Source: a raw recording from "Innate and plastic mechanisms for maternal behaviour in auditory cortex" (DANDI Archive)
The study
The authors image calcium in excitatory or inhibitory neurons of the auditory cortex of female mice while playing pure tones, recorded pup distress calls, and calls morphed to be faster or slower. They ask how much of the cortex's sensitivity to pup calls is innate and how experience with pups and oxytocin shape it.

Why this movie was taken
It is one of many recordings made to compare responses before and during co-housing with a mother and litter. This is a baseline session in pup-naive virgin female NV33 (C57BL/6), in vivo. Calls with changed inter-syllable interval were played; the session name suggests versions of call j1a, listed as non-prototypical. Sound times are not stored. One grey two-photon panel shows a calcium indicator (type not recorded) in inhibitory neurons; a cell brightens as calcium rises with firing. The clip covers 0 to 58.62 s, 230 frames about 0.26 s apart, taken from raw frames 468-701 of 2020. A 5-frame (1.3 s) running mean and spatial smoothing blur fast events; remaining fine flicker is photon noise. Contrast is fixed; motion and bleaching are uncorrected. Scale is unknown, and orientation may be rotated or mirrored. The excerpt was not chosen for its content.

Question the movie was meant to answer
Do inhibitory neurons in a naive female change brightness while tempo-morphed pup calls are played, and which cells, when and how much?

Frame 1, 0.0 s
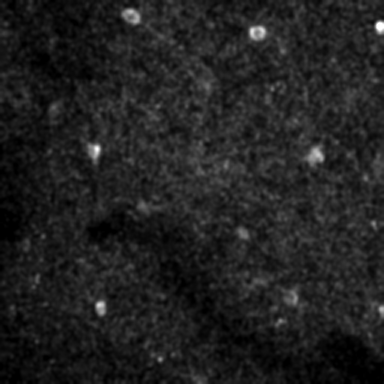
The imaged tissue is a thin plane of living auditory cortex, where a sparse minority of GABA-releasing interneurons carries the calcium indicator. In cortex generally, these cells are driven by thalamic and local excitatory input. They inhibit pyramidal cells and one another, shaping when and how strongly the circuit answers each syllable. Spikes open voltage-gated calcium channels, and the indicator reports the resulting calcium rise, which outlasts the spikes. Altering the interval between call syllables asks whether this inhibition is sensitive to tempo before the female has any experience of pups.

About ten cell bodies stand out, scattered far apart as expected of interneurons. Two neighbours are rings with dark centres, so their indicator sits in the cytoplasm and is largely kept out of the nucleus, usual for healthy expression. Others look filled, including a tapering cell that probably shows the base of a dendrite; they may be cut off-centre, hold more calcium, or express heavily. The dim haze between somata is probably labelled dendrites and axons, and the dark bands are probably blood vessels or their shadows.

One frame gives only a baseline: brightness mixes resting calcium with expression and focus, so no cell can yet be called active or sound-driven.

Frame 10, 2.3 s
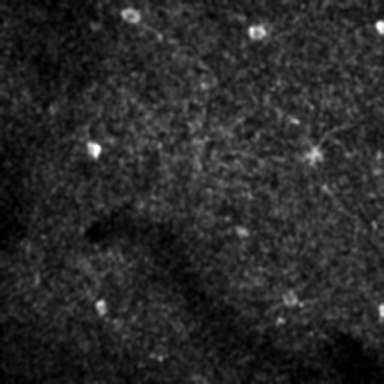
Labelled neurites are probably beginning a shared calcium rise, as dendrites and axons of many interneurons are recruited together. From about 1.5 s the haze of processes brightens across the tissue, by about a quarter at 2.3 s, while almost nothing dims and the tissue barely moves sideways. The star-shaped interneuron reveals thin branches at the same time; its soma dims slightly and then recovers. A shift in depth would normally lose some structures as it exposes others, so calcium explains this better, although a small change of focus cannot be excluded.

The branches radiating from the star-shaped cell suggest a multipolar interneuron, whose dendrites gather input from many directions.

The tapering cell dims a little until about 0.8 s, then brightens by about half by 2.3 s. It gains more than the processes around it, so its own firing has probably increased too. Sound could drive both, but so could movement or arousal, and a single rise without sound times cannot be called a call response.

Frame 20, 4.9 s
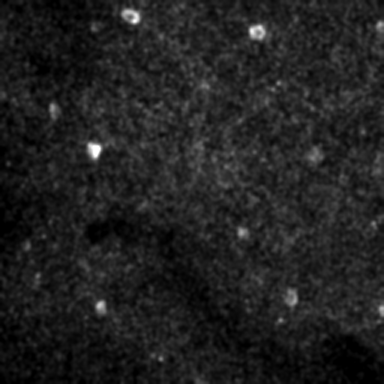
The neurites' shared calcium rise has peaked and decayed within a few seconds, as expected from a brief burst of common input. The haze is highest near 3.1 s, about half above its starting level, and is back to baseline by 4.9 s. The star-shaped interneuron's soma and curved dendrite brighten and fade with it. The fall, like the rise, runs in one direction almost everywhere, which fits calcium being cleared from many processes better than a new cut through the tissue. The star-shaped soma ends dimmer than it began, so a small drift may add to the decay.

Some somata respond more strongly and for longer than the neurites. The tapering cell nearly saturates by 3.1 s and is still very bright at 4.9 s. The small soma across the vessel from the lower ring-shaped cell rises by about three quarters and decays more slowly than the haze. A faint soma beyond the tapering cell brightens only at about 4.6 s, so it is either late or brought into focus.

Sound, movement or arousal could supply the shared drive; one event cannot separate them.

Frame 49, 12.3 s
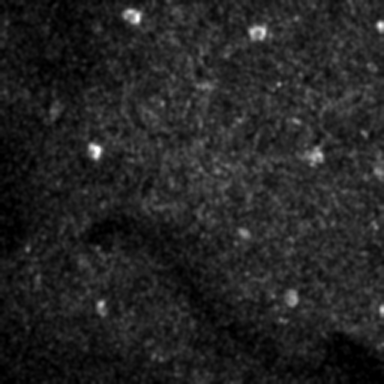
Individual interneurons are losing and regaining calcium on a slower time scale now that the shared burst is over, with a slow drift of the plane probably contributing. The tapering cell falls by about a third from its peak by 7-8 s, then climbs from about 10 s to a second high near 11.5 s and eases again. The small soma across the vessel from the lower ring-shaped cell follows the same course, lowest near 9 s and partly recovered by 11.5 s. Two separate cells rising and falling together suggests shared drive, and the haze of neurites also lifts slightly from about 10.5 s.

The star-shaped interneuron differs: its soma is dim until about 7.4 s, brighter by 9 s, and stays fairly bright through 12.3 s, with short dendrite stumps at its edge. Such a plateau could be modest sustained firing or a better cut.

A thin, beaded process crosses the neuropil at 6.1-7.4 s and is gone by 8.7 s. Beaded dendrites and axons are common in interneurons, but this one may simply have passed through focus.

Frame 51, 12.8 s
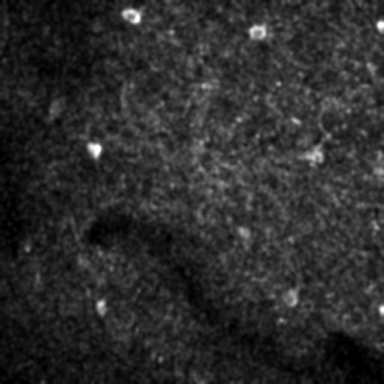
Labelled neurites are probably gaining calcium together for a second time, about 10 s after the first shared rise. Within half a second the haze brightens over most of the tissue while almost nothing dims, and the tissue hardly moves sideways. The star-shaped interneuron regains a dendrite, now traceable from the soma through a small bright swelling, although its soma brightens only slightly. This fits calcium entering fine processes at least as strongly as cell bodies, as synaptic input to dendrites and firing axons would produce.

The probable vessel stands out more sharply because it carries no label and takes no part. Short processes also appear beside the lower ring-shaped cell and its outline changes, so a slight change of cut may accompany the rise.

The tapering cell is gaining again after its dip near 12.3 s, so somatic firing probably increases as well. The averaging spreads the onset over about a second. Sound, movement or arousal could each recruit so many processes at once, and two events do not yet choose between them.

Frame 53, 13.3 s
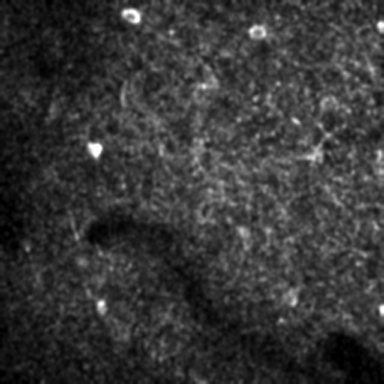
The shared calcium rise is still building and now reaches neurites across the whole tissue. Almost no labelled structure becomes dimmer, which favours calcium entering many dendrites and axons over a new cut. In visual cortex, the neuropil likewise answers stimuli more reliably than neighbouring cell bodies (PMC5519560). The star-shaped interneuron's dendrites sharpen, and the swelling noted earlier now looks like a branch point, where short arms diverge. Neurites also brighten far away, including a thin pair beside the vessel and fine strands in the upper tissue. The arms differ from those seen near 3 s, so either other branches are active or the cut is slightly different.

Somata join unequally: the tapering cell, the soma across the vessel and the first upper ring-shaped cell brighten, while the second upper ring-shaped cell changes little.

Just past the branch point, labelled processes partly surround a dark, round gap, probably an unlabelled cell body. Inhibitory processes do border pyramidal somata in cortex, but no contact can be shown here.

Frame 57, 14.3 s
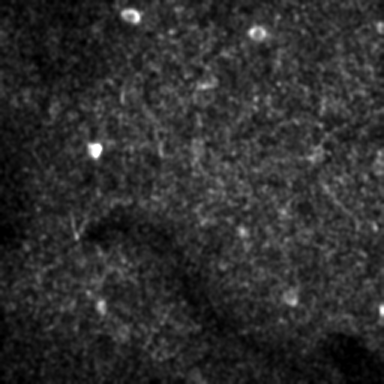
The neurites' shared calcium rise has peaked and is decaying. The haze reaches its maximum near 13.6 s, about two thirds above its level before the event and the strongest so far, then falls across the whole tissue by 14.3 s. The star-shaped interneuron's branch point and most of its arms fade with it, leaving a faint soma. No part of the tissue gains appreciably: a long neurite below the star-shaped cell, a V of two processes beside the vessel and the body of the lower ring-shaped cell look clearer mainly because the haze around them is thinner. A general loss with no matching gain fits calcium clearance after common input better than the plane leaving this depth.

The rise and fall lasted little longer than the averaging window, so the underlying burst of activity was probably briefer.

The tapering cell stays very bright as the neurites dim. Its calcium probably outlasts theirs, as expected if its soma fired a longer train or clears calcium more slowly.

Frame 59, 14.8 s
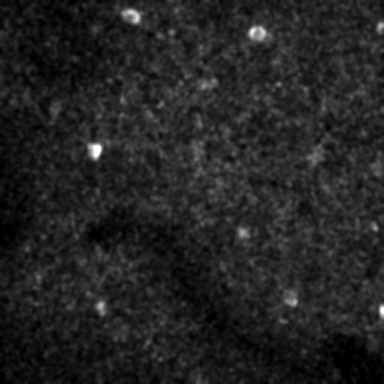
Neurite calcium is returning to its resting level, ending the second shared event about two seconds after it began. The haze fades everywhere by 14.8 s, and with it go the long neurite below the star-shaped interneuron and the V beside the vessel. The star-shaped soma keeps only a faint, blurred patch and a trace of one branch, dimmer than before the event, so a fall in its own calcium or a slight drift may add to the loss.

The larger somata fall less: the two upper ring-shaped cells stay bright, and the lower ring-shaped cell keeps its body with a clearer rim. Thin processes have a large surface for their volume and usually clear calcium faster than cell bodies, which would produce this order. The smooth fade partly reflects the running average, so its speed cannot be read as a decay constant.

The tapering cell stays bright but regains its pointed outline as its brightness eases, so its calcium is probably beginning to fall.

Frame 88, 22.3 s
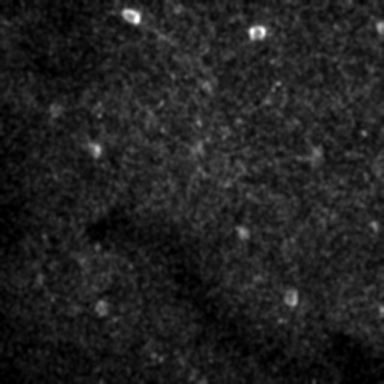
The tapering interneuron is losing the brightness it regained with the second shared rise, probably because its calcium is falling as firing slackens, though a slow change of depth may accompany it. It dims unevenly, recovering partly after 16.1 s, then weakens clearly between 19.7 and 22.3 s. The two upper ring-shaped cells stay bright, the first even gaining until about 20 s, so bleaching or a general loss of light is unlikely. Across the vessel from the lower ring-shaped cell, a small filled soma dims over the same period and becomes a faint ring, either losing calcium too or being cut through its nucleus.

The star-shaped interneuron follows a different course: its soma brightens until about 19.5 s, then fades by 22.3 s, which could be a modest, slow calcium rise or drift. The small soma between the second upper and lower ring-shaped cells brightens briefly near 18 s.

The haze of neurites stays low throughout, so these somatic changes belong to single cells rather than to another shared event. None of them resembles the brief bursts near 3 and 13 s.

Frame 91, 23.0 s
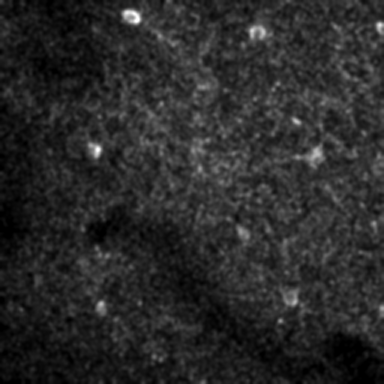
A third shared calcium rise is starting in the labelled neurites, at the same interval of about 10.2 s that separated the first two. From 22.5 s the haze grows across the tissue with almost no losses. The star-shaped interneuron's soma brightens and gains sharper corners where dendrites leave it, and a compact spot nearby, perhaps a dendritic swelling or a process cut end-on, strengthens as it did before. The tapering cell and the soma across the vessel also begin to recover.

The second upper ring-shaped cell is the clear exception: it dims by about a sixth while its neighbours gain. It could be inhibited, since interneurons restrain one another, or it could be leaving focus.

So regular an interval suggests an external trigger. In other recordings of this mouse with pup calls the shared rises also keep to a 10.24 s grid, and in another female hearing pure tones they come about every 5 s, so the spacing probably follows the sound programme. This is therefore probably a response to each call. Sounds also evoke small body movements in mice (PMC9905016), which could contribute.

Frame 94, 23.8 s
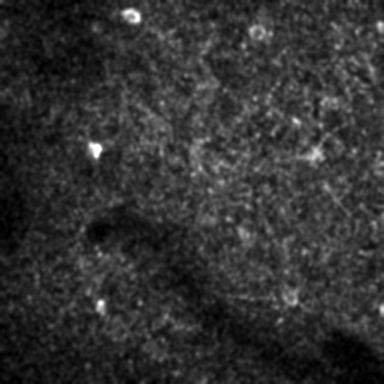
The third shared calcium rise is peaking, and the tapering interneuron is firing along with it. The haze reaches its maximum near 23.8 s, more than half above its earlier level. The star-shaped cell's soma roughly doubles in brightness within two seconds, its curved dendrite re-emerges, and the neurite below it lengthens. A beaded process appears beyond this cell, and a thin one between the vessel and the lower ring-shaped cell sharpens from 23.3 s.

The tapering cell nearly doubles in brightness between 22.3 and 23.8 s, and the small soma across the vessel gains by about two thirds. These two somata also rose with the neurites near 3 and 13 s, so they are probably the most consistently driven cells here. The small soma between the second upper and lower ring-shaped cells only looks fainter because the haze around it grows.

The second upper ring-shaped cell falls further, to about three quarters of its brightness at 22.3 s, while keeping its outline. Suppression during the shared drive is plausible, though a slight change of cut would look similar.

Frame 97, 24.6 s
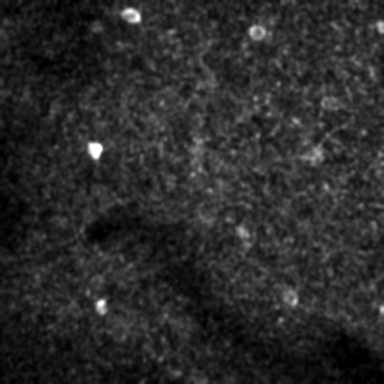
Neurite calcium is falling while the most strongly driven somata are still gaining. The haze dims across the tissue from 24.1 s, and the star-shaped interneuron's soma and the compact spot nearby dim with it. Its curved dendrite and branch point stay traceable at 24.6 s in the same place, so the plane has hardly moved relative to this cell and calcium clearance is enough to explain the dimming.

The tapering interneuron grows fuller and nearly saturates, and the small soma across the vessel reaches its own maximum at about the same time, nearly a second after the neurites peaked. The same lag appeared near 4 and 14 s in the tapering cell. Sustained firing, slower calcium clearance in a large soma and slow indicator kinetics could each delay a soma's peak.

The second upper ring-shaped cell is recovering its rim around the nucleus as the shared drive ends. That order fits release from inhibition, but a small return of focus would give the same picture.

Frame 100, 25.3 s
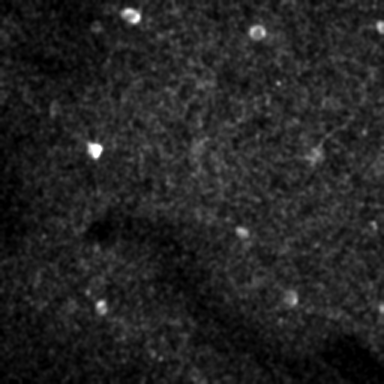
Labelled neurites are returning toward resting calcium after the third shared rise. The haze dims steadily from 24.6 to 25.3 s, on both sides of the probable vessel, while the star-shaped interneuron keeps its curved dendrite in the same place and its soma dims only modestly. The loss is general and the geometry stable, as expected for calcium clearance. The compact spots near the star-shaped cell fade with the haze. The small soma between the second upper and lower ring-shaped cells keeps its brightness and so stands out as a clean oval.

The somata return on separate schedules. The soma across the vessel is already falling from its peak, while the tapering cell stays very bright with a more angular outline. Longer firing or slower clearance in the tapering cell would explain the difference. The two upper ring-shaped cells hold steady, so light has not been lost generally.

The event as a whole again lasted about two seconds in the neurites and longer in a few cell bodies, matching the two before it.

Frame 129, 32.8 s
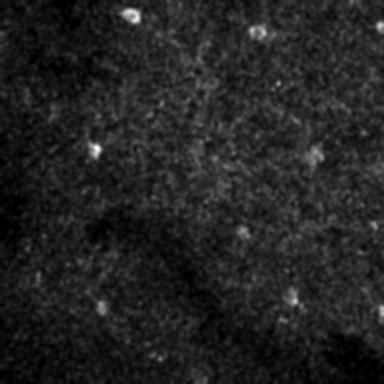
The tapering interneuron is probably firing in bouts between shared events, because its calcium signal falls and recovers while the haze of neurites stays low. It drops to about half by 26.9 s, rebuilds by 28.4 s, dims again near 30 s and is bright by 31.5 s, staying in place throughout. The first drop is partly the decay from the third shared rise. The later dip and recovery have no matching change in the neurites, so the cell's own calcium is the better guess there.

Other cells keep different time. The star-shaped cell's soma is dim at 26 s, partly recovered at 28.4 s and steady after that. Both upper ring-shaped cells weaken by about a fifth near 28 s, and the first then recovers; drift of the plane could contribute to this.

By 32.8 s the haze is beginning to rise again, the star-shaped soma brightens and the lower ring-shaped cell shows short projections. This is when a fourth shared rise would be due on the 10.2 s spacing, which supports a regular trigger such as repeated sound.

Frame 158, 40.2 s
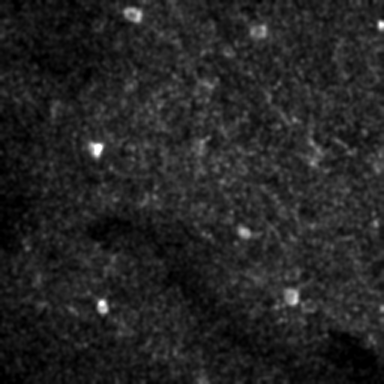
A fourth shared calcium rise passes through the neurites on schedule but is weak, and several interneurons then change calcium on their own. The haze peaks near 33.5 s, only about a quarter above its resting level, as the star-shaped soma brightens briefly and the tapering cell barely changes. A different sound version, adaptation or a changed brain state could each reduce the response.

The tapering cell and the small soma across the vessel then brighten together, the latter nearly doubling by about 36.6 s. Both are dim at 38.4 s and rising again by 40 s. Their similar course across shared and private episodes suggests common input or direct coupling.

The lower ring-shaped cell dims near 37.6 s and nearly doubles in brightness by 39.4 s, its largest rise so far, while the small soma between it and the second upper ring-shaped cell gains more modestly. The second upper ring-shaped cell dims. The tissue slips slightly and neurites by the star-shaped cell change at the same moment, so a movement, perhaps with arousal, accompanies these rises, and part of them may be a new cut.

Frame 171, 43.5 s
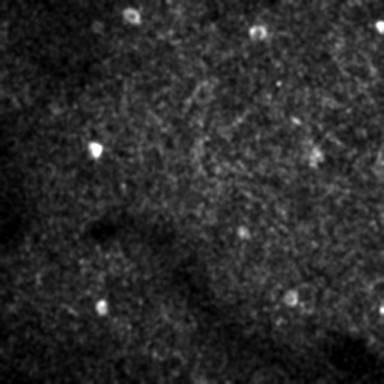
The plane is probably drifting slightly between events, and then a fifth shared calcium rise begins in the neurites. One of the star-shaped interneuron's dendrites shortens from 41.2 s and is mostly lost by 43.0 s, while its soma widens and brightens. The second upper ring-shaped cell sharpens into a bright rim around a dark nucleus, and the lower ring-shaped cell falls back from its high. The tissue settles sideways over the same period, so drift probably explains some of these gradual, opposite changes, although falling calcium would also dim the lower ring-shaped cell.

The last half second is different: the haze of neurites rises abruptly over most of the tissue, together with the star-shaped soma, its nearby compact spot, the tapering cell and the soma across the vessel. The onset comes about 10 s after the weak rise near 33 s, so five successive events now fit the same spacing. A repeated sound is the likeliest trigger, acting on the cortex directly or through movement and arousal.

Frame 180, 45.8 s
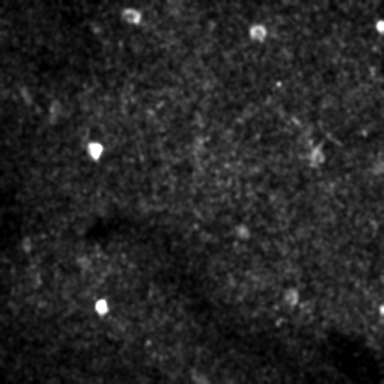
The fifth shared calcium rise peaks and decays in the neurites, while two somata carry it much longer. The haze is highest at about 44.0-44.3 s, roughly half above its resting level, and falls steadily by 45.8 s with almost no structure gaining as it goes. At the peak the star-shaped interneuron's dendrite reconnects to its branch point and distant neurites sharpen.

The small soma across the vessel rises with the neurites and keeps climbing after they fade, ending well over half brighter than before the event. The tapering cell saturates and stays very bright. Continued firing after the shared input would explain both, and the same two cells also outlasted the neurites near 24 s.

The second upper ring-shaped cell does not share the rise and brightens only as the haze fades, as it did near 24-25 s. A cell held back during the shared drive and released afterwards would behave this way.

The star-shaped soma broadens around a darker centre, probably its nucleus, and a faint soma beyond the tapering cell returns, so the cut has changed slightly too.

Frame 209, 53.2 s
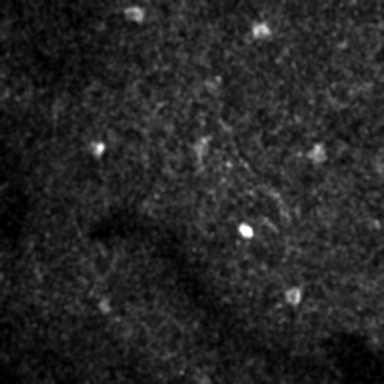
Two interneurons show strong calcium rises of their own, seconds apart and away from any shared neurite event. The second upper ring-shaped cell climbs to about half above its earlier brightness by 47.1-47.6 s, then falls back within about a second, with the haze at its lowest. The tapering cell and the soma across the vessel meanwhile lose about half their brightness by 48.6 s, so activity passes from one set of cells to another.

The small soma between the second upper and lower ring-shaped cells stays dim until about 50.2 s, then jumps by more than half within a second and climbs in a second step to become the brightest cell by 53.2 s, keeping its compact oval shape. A stepwise climb suggests repeated bursts of firing.

The tissue slides sideways from about 51.5 s. Curved neurites and a soma with a descending process then appear, so the cut changes as well. The small soma's first step came before that slide, so a new cut alone does not explain it. A movement, perhaps with arousal, may have accompanied its firing.

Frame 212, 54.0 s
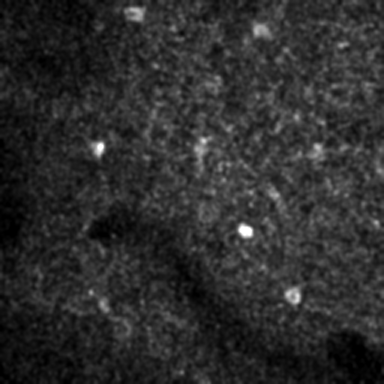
A sixth shared calcium rise is starting in the neurites, about 10 s after the fifth, while the small soma between the second upper and lower ring-shaped cells keeps its high calcium. From about 53.3 s the haze grows over most of the tissue, with few losses. The soma with the descending process and the tapering cell brighten with it. The soma across the vessel barely responds, so it does not follow every event equally.

The small soma was bright before this rise began and hardly gains from it. Its firing is therefore probably not driven by the same trigger, although near-saturation could hide a further increase.

The star-shaped soma dims slightly as processes around it brighten, and the second upper ring-shaped cell dims as it did near 24 s. The tissue is still displaced sideways, so a changed cut contributes to these losses. Suppression of the second upper ring-shaped cell during shared drive also remains possible.

The timing fits a repeated sound, with the usual caution that a sound-evoked movement could share it.

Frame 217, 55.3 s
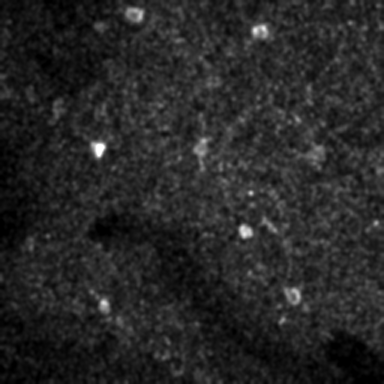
The sixth shared calcium rise has peaked and is decaying, and again the tapering interneuron outlasts the neurites. The haze is highest near 54.3 s and falls across the tissue by 55.3 s. The soma with the descending process dims with it, while the tapering cell keeps brightening into a full triangle and the soma across the vessel brightens only now. Both cells also peaked after the neurites near 24 and 45 s, so a lagging, longer calcium signal is a regular feature of these two.

The small soma between the second upper and lower ring-shaped cells dims by about a fifth after 54.3 s without moving, probably because its firing slackens. Loss of the surrounding haze accounts for part of that. A short process sharpens beside it as a neighbouring one fades, so the cut is changing a little too.

The second upper ring-shaped cell regains a bright rim around its nucleus as the haze falls, repeating its recovery near 25 and 45 s. The star-shaped soma broadens into a diffuse patch, which fits the continuing sideways displacement better than activity.

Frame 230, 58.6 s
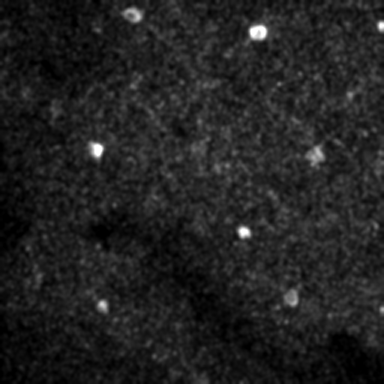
The second upper ring-shaped cell is probably gaining calcium as its firing increases, a rise as large as the one it showed near 47 s. Its rim brightens strongly between 57.3 and 58.6 s while a small dark nucleus remains. The haze stays low and its upper neighbour does not brighten, so neither shared neurite drive nor a general gain in light explains this. Both of its large rises came about 4 s after a shared event in which it had stayed flat or dimmed; rebound after suppression is possible, but two cases are few.

The small soma rebrightens by 56.8 s and is still far brighter than at 48-50 s once the tissue has slid back toward its former position. Its calcium has therefore really risen, whatever the slide added. The same return carries the bright cell at the edge back into view, and the soma with the descending process has faded.

In this naive female, the neurites and at least two somata probably respond to sounds on a regular schedule, while other interneurons fire at times of their own. Which tempo was played each time cannot be known here.

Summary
Inhibitory interneurons in auditory cortex shape the timing and strength of sound responses by restraining pyramidal cells and one another. When they fire, calcium enters and their indicator brightens. Here two patterns overlap: brief calcium rises shared by neurites across the tissue, and longer changes in single cell bodies.

The shared rises peak near 3.1, 13.6, 23.8, 33.5, 44.0 and 54.3 s, every 10.24 s on average, and last about two seconds in the neurites. They add brightness almost everywhere and remove it almost nowhere, with little sideways movement, so calcium explains them better than a shift in depth. The tapering cell and the small soma across the vessel from the lower ring-shaped cell rise with most of them and often stay bright longer. The second upper ring-shaped cell does not join, dims in some, and brightens strongly on its own near 47.5 and 58.5 s. The small soma between it and the lower ring-shaped cell jumps at about 50.5 s, climbs until 53.5 s and is still bright at the end. The tissue does slide sideways between about 51.5 and 58 s, and smaller changes of cut occur elsewhere.

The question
Probably yes, inhibitory neurons do change brightness with the sounds, although sound times are not stored and the link is inferred. The rises keep to a fixed 40-frame grid counted from the start of the recording. Two other recordings of this mouse with pup calls and one of another female keep to a similar grid, though some grid times in the pitch-shifted session show little. That second female's pure-tone session shows about 5 s spacing instead, and a third female shows no clear rhythm. The neurite signal peaks within about a second of the inferred onset, a quarter to two thirds above rest on the displayed scale. The tapering cell and the soma across the vessel are the best candidate call-responsive somata; the tapering cell nearly doubles at 23.8 s. The small soma's climb and the second upper ring-shaped cell's late rises fall outside the shared events, so they are probably spontaneous, delayed or linked to arousal. True amounts are unreliable, because bright cells saturate and averaging blurs onsets. Tempo preference is not answered, since which version was played each time is unknown.

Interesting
1. The shared neurite rises follow a regular schedule, but their size varies, strongest near 13.6 s and weakest near 33.5 s. Tempo, adaptation or brain state could set the size. Confidence that sound triggers the rises is moderate to high, and in any tempo effect low. Sounds also evoke small, stereotyped movements in mice (PMC9905016), so the raw frames should be aligned with the sound log, motion traces and pupil size.

2. The tapering cell and the soma across the vessel rise and fall together, in shared events and between them. Common input or electrical coupling between interneurons of one type could link them. Confidence in the co-variation is high, and in its cause low. Paired recordings or cell-type labels would test it.

3. The second upper ring-shaped cell dims during the event near 24 s and twice rises strongly about 4 s after a shared event. It may be suppressed by other interneurons and then rebound, or leave focus briefly. Confidence is low. A calcium-insensitive second label would separate the two, and more repeats would show whether the late rise is reliable.

